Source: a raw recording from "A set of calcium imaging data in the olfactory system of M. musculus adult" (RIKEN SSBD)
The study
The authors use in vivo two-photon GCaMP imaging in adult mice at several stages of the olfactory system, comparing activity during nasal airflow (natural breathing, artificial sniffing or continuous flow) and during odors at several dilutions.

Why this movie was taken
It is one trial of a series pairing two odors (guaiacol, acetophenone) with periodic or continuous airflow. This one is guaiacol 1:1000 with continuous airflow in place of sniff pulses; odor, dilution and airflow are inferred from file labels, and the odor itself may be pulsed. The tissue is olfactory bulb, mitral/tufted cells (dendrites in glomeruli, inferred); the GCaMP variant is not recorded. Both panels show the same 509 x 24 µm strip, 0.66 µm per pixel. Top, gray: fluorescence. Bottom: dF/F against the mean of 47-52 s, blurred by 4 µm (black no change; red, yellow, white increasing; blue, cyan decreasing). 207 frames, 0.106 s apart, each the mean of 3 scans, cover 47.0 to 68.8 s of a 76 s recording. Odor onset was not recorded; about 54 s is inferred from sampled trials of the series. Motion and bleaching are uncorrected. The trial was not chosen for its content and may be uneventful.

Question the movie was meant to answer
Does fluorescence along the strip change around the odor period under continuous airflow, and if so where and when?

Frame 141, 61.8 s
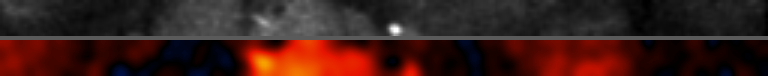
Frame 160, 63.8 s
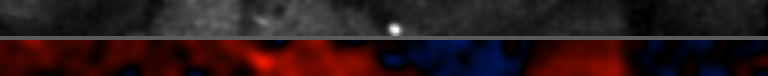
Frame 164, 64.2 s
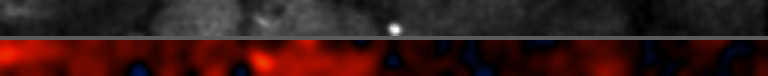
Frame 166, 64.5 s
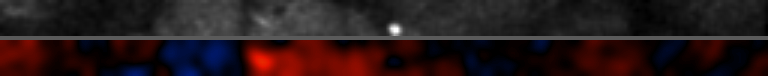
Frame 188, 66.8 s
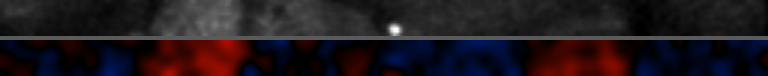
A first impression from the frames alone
Calcium rises again after the pulses stop and stays raised for about 6 s. Seen: this group falls to about 7% at 61.1 s, climbs to about 20% by 61.4 to 61.9 s with no pulse, and stays mostly 10 to 20% up until about 67 s while the adjacent strong responders are at or below baseline. Inference: an off-type or rebound response, release from inhibition by the neighbouring glomerulus, recurrent excitation, or odor lingering near these receptors. A rise after the fall is hard to explain by slow calcium clearance.

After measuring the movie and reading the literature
A glomerulus brightens again after the odor stops
In both of two trials with the smell guaiacol, one small patch of a living mouse's olfactory bulb dimmed when the odor pulses ended, brightened modestly again within about one to two seconds and stayed raised for about six seconds, and in none of four trials with another smell; why it does so was not tested.

What could not be tested comes first. There were no blank-air trials, no varied odor durations, no block of inhibition and no receptor-neuron imaging. Cause, and locking to odor offset, are therefore open.

Mitral and tufted cells send dendrites into glomeruli, each serving one odor receptor type. Here guaiacol drives two regions hard in ten pulses about 0.6 s apart. Between them, ending at a dark gap, lies a dimmer patch that the first reader saw brighten again after the last pulse.

The patch is raised after odor in 2 of 2 guaiacol trials and 0 of 4 acetophenone trials. In the dF/F panel it falls to about 7% at 61.1 s, averages 16% at 61.3-63 s and is still 7% at 66-67 s, while the strong responders are within a few percent of baseline. The repeat trial has the same course and map. Acetophenone drives the patch strongly and leaves an undershoot.

The second rise is less firm than the elevation. In a window chosen after seeing this trial, both trials exceed everything before odor, the repeat trial being the independent check. Timed from the last pulse only the repeat trial passes; tested as a sharp dip only this one does. The null contains only 12 independent stretches.

Projection and averaging matter. Each frame averages three scans, which blurs the dip but cannot make six seconds of elevation. Motion contributes 3% or less. Light from the bright neighbours does inflate the patch during the pulses, but is almost gone after 61.3 s, so the late signal is the patch's own. Whether the patch was truly quiet during odor depends on the scatter fraction: uncorrected it is higher during odor; it is lower if more than about 0.64-0.76 of the gap signal is scatter. The film was excerpted at 68.8 s, after the signal had nearly ended.

I favour an off-type or rebound response at about 45%. Lingering guaiacol is at about 30%, because two other regions also stay raised, though neither rises again. A sustained response exposed at odor end is at about 20%. Slow clearance alone is rejected, since the patch climbs again and recovers quickly from larger acetophenone signals.

The nearest paper opened, PMC4219419, reports occasional mitral off-responses; PMC3578271 reports OFF and rebound juxtaglomerular cells. Left as new, at most, is a glomerulus-sized after-rise to one odor with an undershoot to another, in one field. The source paper was not found and may plot it. This is a repeated but modest case of a known kind.

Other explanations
1. Residual guaiacol under continuous airflow reaching a sensitive glomerulus (about 30%). For: A and C have tails; E and C both end near 66-67 s; residual E-A correlation is 0.66 and 0.86. E-C correlation is inconsistent, -0.21 in 126 and 0.89 in 125. Against: D and F, the strongest responders, are near zero by about 61.3 s, and E rises when concentration should be falling. It would need non-monotonic sensitivity or fading inhibition, so it overlaps with the favoured account.
2. A sustained response present during the odor and exposed at its end, with a brief trough (about 20%). For: troughs between pulses are 0.41-0.67, like the later plateau, and the scatter fraction is unknown. Against: E climbs after 61.1 s in both trials, and fitted scatter leaves little sustained signal during odor.
3. Slow calcium clearance alone (under 3%): E rises again, and it clears quickly after far larger acetophenone signals.
4. Motion, focus, bleaching or display artefact (about 2%): shift test 3% or less.
5. Spontaneous or breathing-related fluctuation: unlikely for the elevation (9 of 9 bins in 2 of 2 guaiacol trials, 0 of 9 in 4 of 4 acetophenone trials), not fully excluded for the small rise.

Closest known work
Nearest opened: PMC4219419 (Adam et al. 2014): mouse two-photon; mitral cells 'occasionally showed off-responses', none detected in almost 1000 external tufted cell-odor pairs. Same: off response in bulb output cells. Left as new, at most: a glomerulus-sized patch with an after-rise to one odor and an undershoot to another, in one field.
PMC3578271 (opened): juxtaglomerular OFF neurons whose latency follows odor duration, and inhibited cells with rebound firing. Same: post-offset calcium rise or rebound. Differs: juxtaglomerular cells, synthetic dyes, and it made the duration test missing here.
PMC8059884 (opened): glutamate signals onto mitral/tufted dendrites sometimes return slowly to baseline after offset. Differs: no second rise in the passages read.
PMC8127944 (opened): counts 1 s after plume as response because inhibition can induce rebound in tufted cells. Differs: rationale, not a measured example.
PMC11908152 (opened) and PMC8474650 (opened): no match to the offset terms; the abstract of the first describes non-monotonic glomerular outputs, relevant to rival 1.
PMC3761593 (Patterson et al. 2013, odor afterimage; not available): title seen in a reference list; a lead only.

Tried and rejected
Sharp-dip test: passes in 126 only. Rise timed from the last pulse: passes in 125 only. Scatter correction by D with a whole-frame lag fitted poorly; repeated with fractional lags on the gap, D and F (r 0.96-0.98), with the scatter fraction at which the conclusion reverses also computed. Rhythm in the plateau: peak at 1.0-1.2 Hz, no clearer than before odor. Motion: 3% or less. E as merely C's tail: C falls while E rises. A as a second rebound: joint contrast -0.018. My earlier wording that E is lower during odor than after 'with either correction' is withdrawn as unconditional; it depends on the scatter fraction.

